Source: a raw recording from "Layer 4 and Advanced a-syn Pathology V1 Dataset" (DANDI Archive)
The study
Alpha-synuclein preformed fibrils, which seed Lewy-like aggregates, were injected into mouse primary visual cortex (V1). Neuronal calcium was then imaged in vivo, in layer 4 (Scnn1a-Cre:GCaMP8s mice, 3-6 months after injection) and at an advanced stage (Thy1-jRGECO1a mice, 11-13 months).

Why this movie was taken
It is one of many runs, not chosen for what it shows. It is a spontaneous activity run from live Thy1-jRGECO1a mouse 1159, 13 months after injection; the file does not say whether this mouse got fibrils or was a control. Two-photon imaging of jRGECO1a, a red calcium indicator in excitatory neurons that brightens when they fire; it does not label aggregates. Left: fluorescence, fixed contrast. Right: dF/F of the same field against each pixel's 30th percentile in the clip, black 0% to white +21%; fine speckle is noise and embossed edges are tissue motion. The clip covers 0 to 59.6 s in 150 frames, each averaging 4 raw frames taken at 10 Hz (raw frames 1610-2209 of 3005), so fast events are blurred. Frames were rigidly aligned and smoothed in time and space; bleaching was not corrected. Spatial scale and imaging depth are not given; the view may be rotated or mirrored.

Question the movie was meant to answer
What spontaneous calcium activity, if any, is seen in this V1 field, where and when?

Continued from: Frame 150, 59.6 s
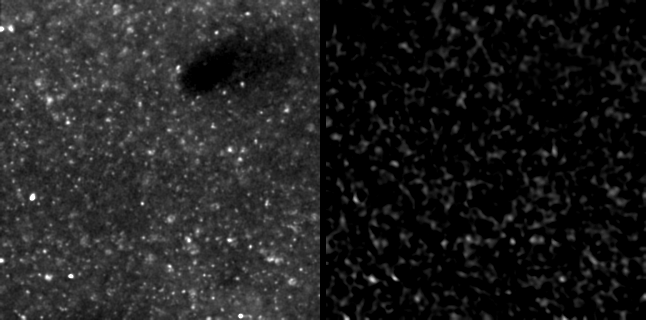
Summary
Excitatory neurons in this living V1 field carry jRGECO1a in a dense neuropil beside a probable blood vessel. Spikes admit calcium, the indicator brightens, and the signal fades as calcium is cleared. Few somata are evident, so most of the signal comes from fine axons, dendrites and steady puncta.

One compact oval brightened past the dF/F ceiling within 0.4 s, peaked at 0.8 s at more than half again its resting brightness and was gone by 1.6 s, probably a short burst. The tissue then moved repeatedly. The neuropil rose about 5% at 8.8 to 9.2 s and less at 17.6 s, across the whole field and with small puncta still sharp, so shared firing is plausible. Rises at 10.4, 33.2 to 34.4, 40.0 and 42.0 s came with dimmed or blurred puncta, so movement probably contributed to them. A diffuse patch beside the vessel fluctuated between about 2 and 23 s. The neuropil was lowest at 50.8 to 51.2 s and stayed quiet to 59.6 s.

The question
The movie answers this partly. The best discrete event is the oval near one side of the field, bright at 0.4 to 0.8 s and half gone at 1.2 s. Its speed fits the half-decay of 0.1 to 0.2 s reported for Thy1-jRGECO1a mice (PMC6181368). Movement overlaps it, but it went out before the tissue recovered and did not return under similar blur at 34.0 s. The best shared events are the neuropil rises at 8.4 to 9.2 s, strongest toward that same side, and 17.6 s, largely cleared by 18.4 s; a slight tilt or depth change is not excluded. Weaker candidates are 20.0 s across the field and 28.0 s near the edge. The patch beside the vessel (4.4, 6.4, 17.6 and 21.2 s) mostly lacks a sharp onset. No frame shows repeated firing of an identifiable neuron or a travelling wave. Sparse activity here does not prove silence, since averaging weakens brief events, and it says nothing about fibrils.

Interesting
The patch beside the vessel swung by a few percent over seconds, more than ordinary neuropil patches of its size, returned at 21.2 s in still tissue while neuropil dimmed, and faded after 23 s. It could be low-rate firing in an out-of-focus cell, or a change in depth; the vessel's dark outline did not change size with it. My confidence in activity is low to moderate. Imaging several depths with a calcium-insensitive label and a vessel dye would separate these.

Several neuropil rises accompanied tissue movement (0.4, 34.0 and 40.0 s), yet at 34.8 s the glow had mostly gone while puncta were still blurred, so blur was not the whole cause. Arousal or locomotion could drive real input alongside the artefact. Movement is likely; a neural share is a guess. Recording running and pupil size, with a static reference channel to correct depth, would test it.

Many puncta stayed bright throughout, changing mainly with displacement. One curved chain lit up at 1.2 to 2.4, 10.4, 34.0 and 40.4 s, each time other puncta lost sharpness, which looks like refocusing. Puncta could be lysosomal jRGECO1a (PMC4846379) or lipofuscin in old cells (PMC10067636). I am fairly sure that most of their changes are not firing, but unsure of their identity. Emission spectra, unlabelled age-matched mice and LAMP1 staining would help; phosphorylated alpha-synuclein staining would test any link to aggregates.

